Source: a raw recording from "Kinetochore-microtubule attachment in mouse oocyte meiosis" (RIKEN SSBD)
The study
The authors ask how the stability of kinetochore-microtubule attachments is regulated in space and time during meiosis I in mouse oocytes, including the roles of Aurora B/C kinase, phosphatase and bivalent stretching.

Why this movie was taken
It is one of two recordings in a session, probably consecutive parts, from a set made to follow kinetochores and chromosomes with the Aurora B/C inhibitor AZD1152. The archive says the drug was added 3 h after nuclear envelope breakdown. The frame of addition and the stage at the first frame are not recorded. The file name says AZD, but the set may include untreated controls. Left: confocal fluorescence, maximum projection of 17 planes 1.5 µm apart; green is mEGFP-CENP-C (kinetochores), magenta is H2B-mCherry (chromosomes). Right: transmitted light, middle plane only. Field 30 µm, 0.119 µm per pixel; 150 frames about 5.14 min apart, 0 to 766.5 min. Sixteen frames are missing and black. Whole-field jumps are probably microscope re-centring. Images are smoothed, contrast is fixed per channel and bleaching is uncorrected, so green dimming need not mean protein loss; projection hides depth. Microtubules are not labelled, so attachments are not seen directly.

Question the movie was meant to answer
How do the positions and arrangement of kinetochores and chromosomes change over time in this oocyte, recorded in an Aurora B/C inhibitor experiment?

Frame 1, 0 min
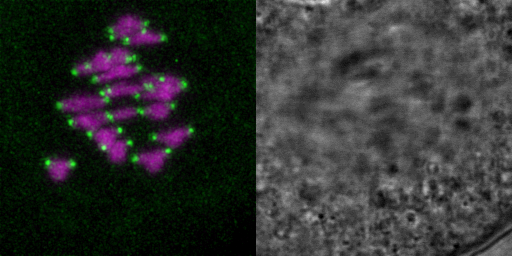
This is a mouse oocyte in meiosis I, the division that separates homologous chromosomes. Its 20 homologous pairs are held together as bivalents by crossovers and arm cohesion, and the two sister kinetochores of each homolog normally act as one unit. In normal oocytes, microtubules of an acentrosomal spindle pull the homologs toward opposite poles, stretching the bivalents, which gather at the equator before anaphase. Aurora B/C kinase phosphorylates kinetochore proteins and destabilises attachments, allowing errors to be corrected; AZD1152 tests what happens when that activity falls, though it is unknown whether this oocyte has received it yet.

The oocyte is probably in prometaphase I with a bipolar spindle already formed. Many bivalents are elongated along one shared, slightly tilted axis, with CENP-C at opposite ends of the H2B-labelled chromatin, as expected if their homologs are being pulled apart. Congression is incomplete: the bivalents are staggered along that axis instead of forming a compact plate, and one lies apart with both kinetochores on the same side of its chromatin, so its attachment may differ. Transmitted light shows no nucleus, and the chromosomes occupy a smoother, granule-poor zone, probably the spindle region, with the oocyte's edge nearby.

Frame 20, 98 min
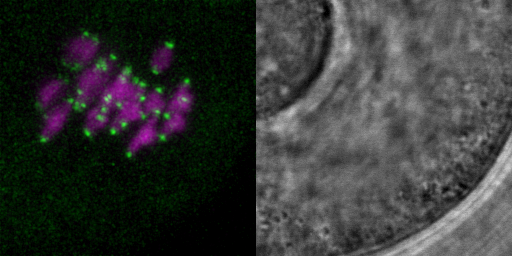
The oocyte remains in meiosis I with its bivalents under tension, while the spindle and chromosomes turn together. The shared kinetochore-to-kinetochore axis steepens by roughly 40°, and faint parallel striations in transmitted light, probably spindle fibres, tilt with it. A rounded body beside the spindle swings around the chromosomes in the same sense and by a similar angle. That favours rotation of the whole oocyte, or of its interior, over a spindle swivelling alone.

The bivalent that lay apart is no longer isolated by about 31 min, so it probably congressed, though its identity is uncertain. Alignment still does not settle: by 62 min another bivalent stands out toward one pole side, by 72 min it touches its neighbours again, and at 98 min one stands apart there with CENP-C at both ends along the spindle axis. It may be oscillating or poorly balanced between the poles, if it is the same bivalent. No homologs visibly separate, so anaphase has not begun, and drug status cannot be inferred.

The rounded body is not a polar body, because the bivalents are intact. Other oocytes of this set contain similar large spheres before nuclear envelope breakdown, so it is probably an injected oil droplet or a vacuole. The fainter chromosomes beside it may lie near the limit of the imaged depth.

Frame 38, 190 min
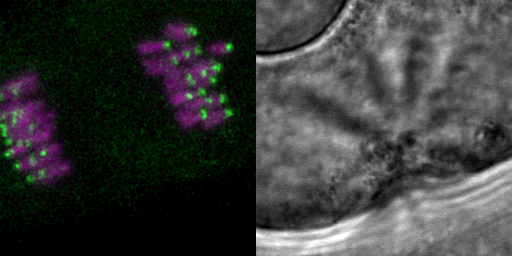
The oocyte enters anaphase I, pulling its homologs apart between about 185 and 190 min. Until then the bivalents stay joined and stretched: the outlying one rejoins the others by about 129 min, and a bivalent that still sits toward a pole at 159 and 165 min is drawn in by 170 min. By 180 min the array has tightened from about 17 by 15 µm to 14 by 12 µm, its most compact so far, so better alignment came before anaphase. At 185 min one dyad-sized chromosome stands clear toward a pole with its CENP-C leading, so one pair of homologs may have parted slightly ahead of the rest.

By 190 min the two sets lie at least 19 µm apart. CENP-C lies mainly on their outward faces and chromatin arms trail inward, as expected for kinetochore-led poleward movement. Close CENP-C pairs suggest sisters travel together. Normally, APC/C activation frees separase to cut arm cohesin while shugoshin protects the centromeres. No laggard is visible between the sets, although one set is cropped, so equal segregation cannot be confirmed.

The cortex now indents between the sets, with granules gathered there, consistent with a cleavage furrow. The rounded body predates anaphase, so it is not this division's polar body. Drug status remains unclear.

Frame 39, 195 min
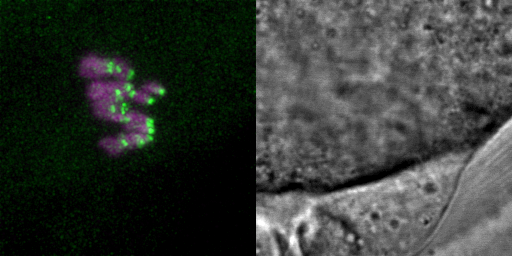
The oocyte is probably still in anaphase I, but the view has jumped to a different position and apparently a different depth, so the loss of one chromosome set is not a biological event. The visible set is probably the fully framed one from the previous view: its CENP-C still faces the same way, arms trail behind, and one chromosome still projects poleward. Its sister set most likely lies outside the imaged volume, so further separation cannot be measured.

The homologs remain grouped, with leading kinetochores and many close CENP-C pairs, as expected if pole-directed microtubule pulling continues and protected centromeric cohesin holds sisters together. Diffuse CENP-C over the chromatin between the kinetochore foci has roughly doubled, while H2B brightness has barely changed. CENP-C may therefore be starting to bind chromatin more widely as Cdk1 activity falls, though the changed depth could contribute. H2B-labelled arms also look more merged, perhaps because the chromosomes are clustering.

The furrow is no longer recognisable along the dark oocyte border. Vesicle-containing material lies beyond that border, but this view cannot establish that it is a polar body, or whether cytokinesis is progressing.

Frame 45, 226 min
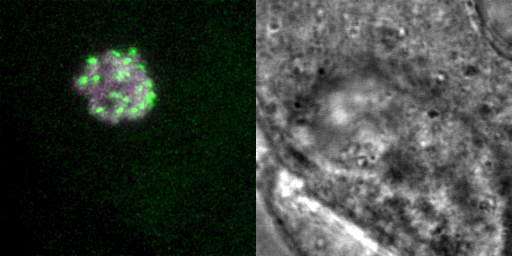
The oocyte is probably passing from late anaphase I into telophase I, its separated homologs gathering into one compact mass. The staggered set tightens at 201 min, has taken in the projecting chromosome as it becomes a crescent by 211 min, and is a nearly round disc by 226 min. Individual arms are no longer distinguishable, while CENP-C foci stay sharp, so kinetochores persist on condensed chromatin.

CENP-C also builds up over the chromatin as a whole. The signal between foci rises by about half from 201 to 226 min, well ahead of H2B, while the cytoplasmic background stays flat. A maximum projection does not add up overlapping layers, so extra chromatin-bound CENP-C is more likely than stacked kinetochores. In chicken cells CDK1 phosphorylation promotes CENP-C binding to CENP-A nucleosomes during mitosis, and CENP-C is mobile in interphase (PMC8942963), so falling Cdk1 activity could change how it binds here, but this is a guess.

CENP-C foci first keep to the leading face, then spread around the rim and across the disc, perhaps because the set turns its pole-facing side toward the objective. From 216 min a dark band lies on the set's trailing side, possibly the boundary of a forming polar body. A faint H2B trace beyond it at the field edge could be the sister set, but view shifts leave cytokinesis unproven. No re-formed nucleus is evident.

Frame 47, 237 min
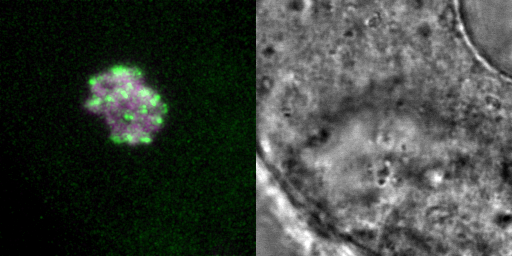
The oocyte still holds one set of homologs in a compact mass, which is probably being reshaped at the end of meiosis I. The nearly round disc becomes more angular by 231 min, and by 237 min it is slightly elongated, with a notch deepening on one side. CENP-C foci remain sharp, with clusters at both ends as well as scattered across the chromatin, and the diffuse CENP-C over the chromatin stops rising. Microtubules reorganising around the set could pull chromosomes unevenly like this, but the mass simply turning would look similar.

The chromatin stays condensed and no nuclear envelope is recognisable. Mouse oocytes normally go from meiosis I to meiosis II without an interphase nucleus, as Cdk1 activity rises again. A granule-poor zone lies beyond a dark arched band that passes behind or in front of the chromosomes. It more likely belongs to the neighbouring compartment than to a spindle around this set, although the transmitted-light plane is shifting. The sister set is not seen, so polar body extrusion remains unproven.

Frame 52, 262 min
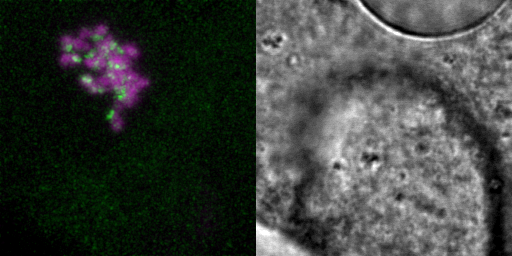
The oocyte is probably moving from meiosis I into prometaphase II: its compact homolog set loosens, as expected if rising Cdk1 activity lets a new spindle form. Up to 247 min the mass only becomes more indented. From 252 min H2B resolves into lumps, probably individual dyads, and by 257 to 262 min one chromosome with its CENP-C signal projects well away from the rest. Many CENP-C foci remain in close pairs, suggesting sisters are still joined.

CENP-C starts to dim by 242 min and falls fastest between 247 and 252 min, just as the dyads begin to resolve. By 262 min its total over the chromosomes is less than half that at 247 min and the haze has largely cleared, while H2B loses only about an eighth. That favours release of extra chromatin-bound CENP-C, although depth may contribute; bleaching seems too slow.

A sharpening, curved dark boundary now outlines a granular domed compartment with a pale zone inside it. Its radius, about 13 to 14 µm, is roughly half that of the oocyte edge seen before anaphase, about 28 µm, so it is most likely the first polar body. Faint H2B within it at 247 and 262 min could be the sister set.

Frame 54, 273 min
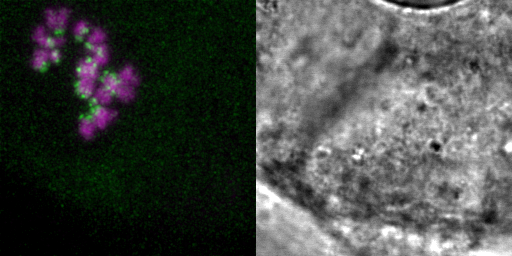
The homolog set is opening out, probably as prometaphase II begins and a new microtubule array forms among the chromosomes. A small group of dyads is already splitting from the rest by 268 min, and by 273 min a gap of a few micrometres separates them. The larger group has broken into lumpy clusters, and the chromosome that projected earlier now lies beside others at the far end.

Many CENP-C foci face the gap or the inner side of their cluster, while H2B-labelled arms point outward. In mouse oocytes, chromosomes commonly surround an early spindle this way, with kinetochores drawn in and arms pushed out by motors. The speed suggests active movement, although rotation could exaggerate it. This is probably not anaphase II: the two groups are very unequal, and close CENP-C pairs persist in both.

The neighbouring compartment's domed boundary looks straighter and fainter, but the view is shifting, so this need not be reshaping. Its identity as the polar body remains unproven.

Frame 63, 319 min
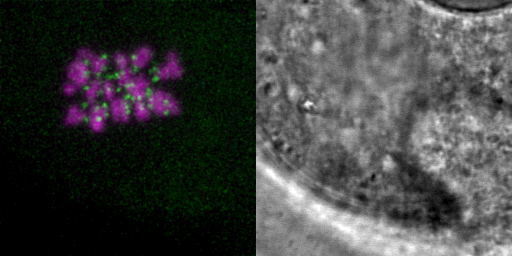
The homolog set is coming back together, as expected if a prometaphase II spindle is organising its dyads into one array. At 278 min the dyads are most open, forming a loose ring with one standing alone and CENP-C largely facing inward. The central gap fills by 298 min, and by 319 min the set is a broad band about 14 µm long and 9 µm wide. Many H2B-labelled arms project from its two long sides, with CENP-C concentrated between them. This is probably chromosomes flanking a young spindle, though microtubules are unseen and no tight metaphase plate has formed. The regrouping argues further against anaphase II.

The sister set appears faintly at 278 min and clearly from 283 to 309 min, condensed and with CENP-C foci, inside the domed compartment across the dark boundary. By 288 to 298 min it too has loosened into lumps. Cytokinesis has therefore partitioned the homologs. The dome, being much smaller than the oocyte, is most likely the first polar body, and the followed set lies in the compartment with the rounded body, so most likely in the oocyte. The boundary and the array turn in the same sense late on, so whole-cell rotation probably contributes to the reorientation and to the sister set's disappearance.

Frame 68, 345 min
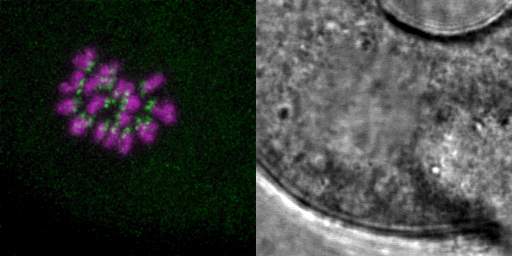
The oocyte is still in prometaphase II, with its dyads kept in one group but not yet drawn into a metaphase plate. The broad band of 319 min does not tighten: its two sides part, and from 324 to 329 min a gap lies between them with CENP-C foci along its edges. By 334 min dyads occupy that gap again, and the set becomes a rounder cluster that changes little from 340 to 345 min.

Dyads are now more separately resolved by H2B, those at the periphery pointing their arms outward while CENP-C lies mostly inward. A young spindle probably gathers kinetochores toward its core while motors push arms out. A hollow, belt-like array turning relative to the objective could also make the gap open and close.

Close CENP-C pairs persist, giving no sign of sister separation. The granule-poor zone around the chromosomes persists too, consistent with a spindle. Drug status remains unclear.

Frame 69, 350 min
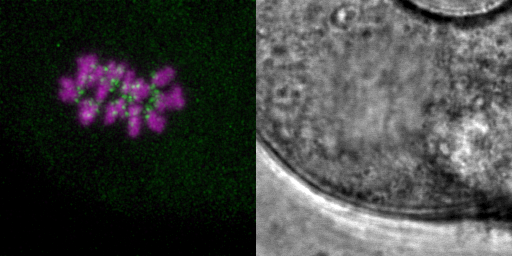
The dyads are drawing into a flatter array, probably because the prometaphase II spindle is again gathering them into a belt around its middle. In this one interval the rounded cluster narrows from about 12 to 10 µm across while staying about 14 to 15 µm long. H2B-labelled arms project from both long sides, and CENP-C foci concentrate in a band between them, densest toward one end. Kinetochores drawn to the spindle's core, with arms pushed outward, would produce this layout.

It resembles the band at 319 min, which later opened, so I would not yet call this a metaphase plate. A hollow belt tilting toward edge-on would look the same, and the oocyte has shifted slightly, with the vesicles in the neighbouring region changing in focus.

Faint striations in the granule-poor zone run roughly across the array, consistent with spindle fibres, though microtubules are unlabelled. No dyads separate from the group, so anaphase II has not begun.

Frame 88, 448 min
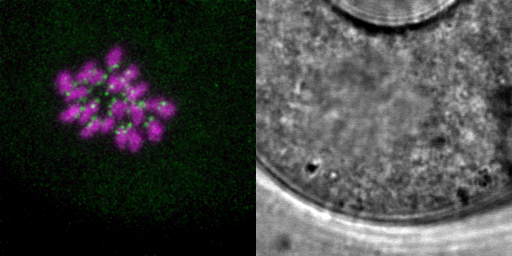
The oocyte remains in prometaphase II for this whole interval, its dyads held in one array but not compacting into a metaphase plate. The flattening at 350 min was therefore transient. By 365 to 381 min the array tilts, and one dyad sticks out from it at 381 min before rejoining by 401 min. A CENP-C-lined gap is present again at 448 min.

H2B now resolves roughly 18 to 20 separate bodies, as expected for one set of dyads. From 365 to 432 min many lie nearly parallel, arms outward and CENP-C at their inner ends. Mouse centromeres sit near chromosome ends, so a spindle that holds kinetochores centrally while pushing arms outward would align them this way. Close CENP-C pairs persist, so sisters show no sign of separating.

The granule-poor zone, probably spindle, also persists. Weakened error correction under Aurora B/C inhibition could delay alignment, but a hollow belt seen obliquely would also look loose, and drug status remains unknown.

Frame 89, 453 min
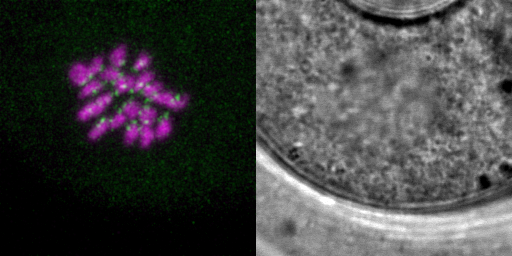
The oocyte stays in prometaphase II, with its dyads shifting within the array but not drawing into a metaphase plate. The CENP-C-lined gap seen at 448 min closes into narrow, slanted clefts in this one interval, while the array's overall size, about 14 µm across, barely changes. Neighbouring dyads have therefore probably swivelled or overlapped, without the whole set being compacted.

On one side, several H2B-labelled bodies now lie as parallel rods. The longest, about 4 µm, carries CENP-C spots along its length, so it may be two dyads overlapping end to end. Spindle microtubules turning chromosomes along a common axis could produce this, but so could a hollow belt tilting relative to the objective. Cortical granules beneath the oocyte surface also change position or focus by more than the surrounding coat shifts, so some rotation is plausible.

Many CENP-C foci remain close together and no dyads split into two opposing sets, so there is no sign of anaphase II. Drug status remains unresolved.

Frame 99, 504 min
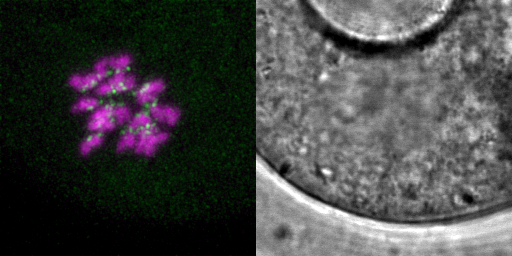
The oocyte remains in prometaphase II, its dyads again drawing together without holding a compact plate. One dyad stands out at 468 min. By 478 min the array has narrowed to an oblique band about 15 µm long and 8 µm wide, with many CENP-C foci along its middle. By 489 min that dyad is back against its neighbours, but at 494 to 504 min a curved CENP-C-lined gap reopens and the array broadens to about 13 µm each way.

Many H2B-labelled arms stay roughly parallel and point outward, so the spindle probably keeps ordering the dyads even though they do not settle. More than five hours after anaphase I, this is longer than mouse oocytes usually need to form a metaphase II plate. Unstable alignment under Aurora B/C inhibition could explain it, but so could a hollow belt turning. The neighbouring rounded body shifts and widens more than the nearby cortex moves, so internal movement or rotation is plausible.

CENP-C foci show no division into opposing sets, so anaphase II has not begun.

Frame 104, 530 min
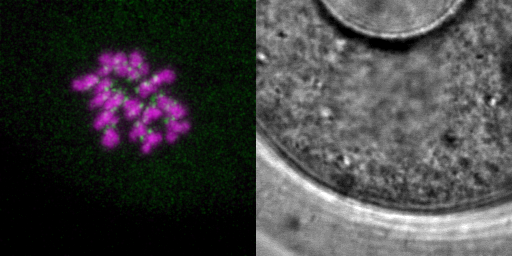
The oocyte is still in prometaphase II, its spindle probably reordering the dyads without gathering them into a plate. The CENP-C-lined gap of 504 min narrows by 509 min, and from 514 to 525 min many H2B-labelled dyads lie as nearly parallel rods, with CENP-C mostly toward their inner ends. This order partly breaks up by 530 min: several dyads look rounder, those at the edge splay outward, and a gap reopens among kinetochores near one end.

One dyad stands slightly apart at 520 min, then lies closer to its neighbours, so individual chromosomes probably still move within the array. The set as a whole stays about 12 to 14 µm across. A belt of dyads tilting from side view toward a more end-on view could explain both the shortened rods and the gap, so fluctuating attachment cannot be inferred from them.

The granule-poor, probably spindle-containing zone persists, and the dyads form no opposing sets, so anaphase II has not begun.

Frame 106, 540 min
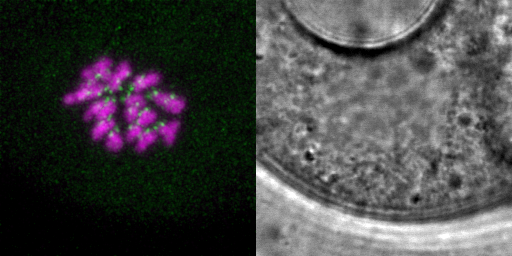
The oocyte remains in prometaphase II, its spindle probably still keeping kinetochores central while the chromosome arms point outward. Order partly returns: several dyads that looked rounded at 530 min appear as rods again, most clearly around one end of the array, where their H2B-labelled arms fan out from a cluster of CENP-C foci. The gap there narrows and now holds kinetochores, but a cleft still divides the dyads further along. The set stays about 14 by 11 µm, so this is local swivelling or a slight tilt of a hollow belt, not compaction into a plate.

The granule-poor zone around the chromosomes looks smoother and more sharply set off from surrounding vesicles, as expected where a spindle excludes organelles, though a change in the transmitted-light plane could also sharpen it. The rounded body shifts about 2 µm, more than the chromosomes do, again suggesting internal movement or rotation. No opposing sets form, so anaphase II has not begun.

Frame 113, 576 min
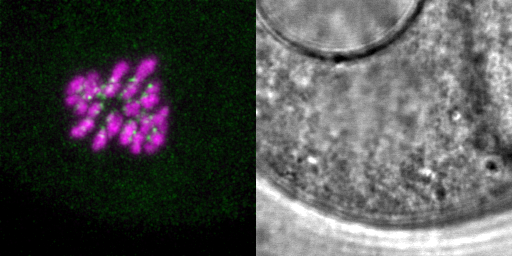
The prometaphase II spindle is probably swivelling as a unit while it brings the dyads into better parallel order. From 556 to 576 min most H2B-labelled dyads become rods sharing one axis, and that axis steepens progressively. Faint transmitted-light striations, probably spindle fibres, are diagonal at 556 min and steeper by 576 min. The matching turn suggests that microtubules and chromosomes rotate together, although whole-oocyte rotation could contribute, as the rounded body shifts by about 3 µm while the nearby cortex outline moves little.

The dyad jutting from one end until 556 min draws level with its neighbours by 576 min, so individual alignment may also improve. The array shortens from about 14 to 12 µm, but its roughly 11 µm breadth does not narrow, and a CENP-C-lined gap that is nearly filled at 566 min reopens. A hollow belt seen obliquely still fits, and this is not yet a compact metaphase plate. No opposing sets form, so anaphase II has not begun.

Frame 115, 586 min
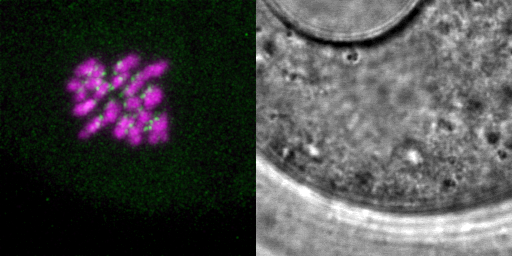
The prometaphase II spindle is probably rocking, not turning steadily in one direction. The parallel axis of the H2B-labelled dyads is still steep at 581 min, then leans back clearly by 586 min. This reverses the steepening I described at 576 min. Faint streaks in the granule-poor zone, near-vertical before, also look oblique now, so microtubules and chromosomes may be swinging together. The vesicles around them change markedly, so a shift in depth or oocyte rotation could contribute.

The CENP-C-lined gap closes into slanted clefts, while the array stays about 12 µm long and shortens only slightly across, to about 10.5 µm. Two rods about 5.5 µm long, one near each end of the array, carry CENP-C along their length. Each is probably two dyads lying end to end, but could be overlap in depth. The dyads are therefore reordering, or their belt is tilting, without compacting into a plate. No opposing sets form, so anaphase II has not begun.

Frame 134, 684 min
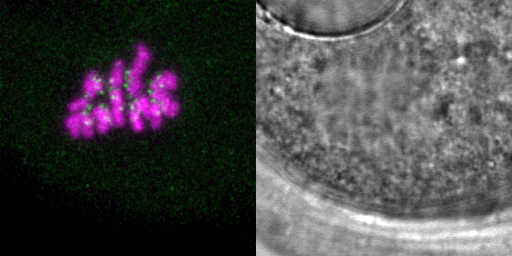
The oocyte is still in prometaphase II, but its dyads end this interval in their most plate-like layout for some time. The parallel H2B-labelled rods steepen to about 70° by 628 to 633 min, lean back to about 50° by 648 min, and stand nearly upright by 684 min, when faint striations in the granule-poor zone run roughly the same way. The rounded body's direction from the chromosomes changes by only a few degrees up to 648 min, so these swings are probably mostly the spindle rocking within the oocyte, not the oocyte rotating, although the array tilting in depth remains possible.

Narrowing is not steady: around 653 min the dyads spread into loose, staggered rows with kinetochore-lined gaps, and the array is about 10.5 µm wide. By 684 min most form a band about 13 to 14 µm long and 9 µm wide, lying across the striations, with many CENP-C foci along its middle. A belt tilting edge-on could also narrow it, and vesicle focus has changed.

One rod projects about 2 µm beyond its neighbours, but nearby CENP-C stays within the band, so an arm is probably being pushed poleward while its kinetochores remain central. No opposing sets form, so anaphase II has not begun.

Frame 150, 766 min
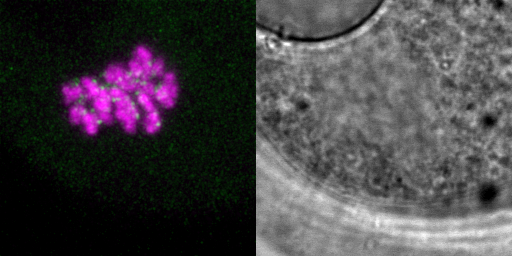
The oocyte ends the recording in prometaphase II or a poorly ordered metaphase II, its spindle holding the dyads in one band whose internal order breaks down. The band of 684 min keeps roughly its size, about 13 µm long and 8 to 9.5 µm wide, to the end. Within it the rods lean past upright by 694 min, and by 705 to 710 min the dyads form uneven clusters with clefts between them. They then close up but splay, one of them bent at 741 min, and their shared alignment is at its weakest. At 766 min they form an irregular oblique band, and many H2B-labelled rods lean the opposite way from 684 min. The spindle may have tilted again, but striations are too faint to confirm this.

Kinetochores also look less central. CENP-C foci still run through the band, but some now sit near the outer ends of rods, so a few dyads may be off the equator or overlapping in depth.

No opposing sets form. Lack of anaphase II is expected, because unfertilised mouse oocytes normally arrest at metaphase II. The persistent disorder would fit weakened error correction, but drug status and attachments remain unknown.

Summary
This mouse oocyte completes anaphase of meiosis I and then builds a second chromosome array that narrows late but stays poorly ordered. In meiosis I, a spindle probably pulls each bivalent's homologs toward opposite poles while arm cohesion resists, so CENP-C marks opposite ends of stretched chromatin (0 min). The bivalents turn with the oocyte's interior, stragglers rejoin, and the array tightens by 180 min. Homologs then separate between about 185 and 190 min, kinetochores leading and arms trailing. One set compacts by 226–237 min and stays condensed, with no nucleus seen, while extra CENP-C coats its chromatin. The sister set lies beyond a dark boundary (283–309 min), inside a dome about half the oocyte's radius and most likely the first polar body.

From about 252 min the mass loosens into dyads, probably as a meiosis II spindle forms. A small group splits away by 273 min, and the dyads regroup by 319 min. They then alternate between bands and open clusters, often with kinetochores inward and arms outward, and from 684 min keep one band about 8 to 9.5 µm wide. No anaphase II occurs, as expected without fertilisation.

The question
The movie answers it partly. Kinetochores begin at the ends of staggered, stretched bivalents (0 min), lead two separating sets (190 min), spread over one compact mass (226–237 min), and then lie mostly inside an array of outward-pointing dyads (350, 530 min). Bands at 350 and 478 min are transient; the one at 684 min keeps its width but loses internal order, with some CENP-C near outer rod ends (766 min).

The movie does not show what Aurora B/C inhibition does. First-part recordings of three other oocytes end roughly 2 to 3 h after nuclear envelope breakdown, so if this is a second part, any drug was probably added near its start; whether this oocyte was treated is unknown. There is no matched control, and microtubules are unlabelled. View jumps, missing frames, projection and rotation also prevent reliable tracking or segregation counts.

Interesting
1. CENP-C spreads over the separated chromatin from about 195 min, peaks near 226–237 min, and clears mostly between 247 and 257 min, while H2B changes far less. Low Cdk1 activity at meiosis I exit might let CENP-C bind chromatin more widely; in chicken cells CDK1 phosphorylation promotes its binding to CENP-A nucleosomes in mitosis (PMC8942963). I am fairly confident of the rise and fall, but not of the cause. Test: quantify three-dimensional stacks and stain endogenous CENP-C alongside Cdk1 activity reporters.

2. Dyads repeatedly lie as parallel rods whose axis swings (556–586 and 617–694 min). In meiosis I a rounded body turned with the chromosomes by a similar angle, suggesting whole-oocyte rotation, but the fast swings of meiosis II (581–586 and 633–648 min) happen with little movement of that body. The second spindle may therefore rock within the oocyte. Confidence is moderate, since tilt in depth is unseen. Test: image microtubules, poles and cortical landmarks in three dimensions, then perturb actin or chromosome-arm motors.

3. A bivalent still toward a pole at 165 min is drawn in by 170 min, the array is tight at 180 min, and homologs part at 185–190 min, with one dyad-sized chromosome ahead of the rest. Anaphase may have waited for alignment, but one oocyte cannot separate cause from timing. Test: faster imaging with Mad2 and securin reporters, with and without AZD1152, and chromosome counts afterward.

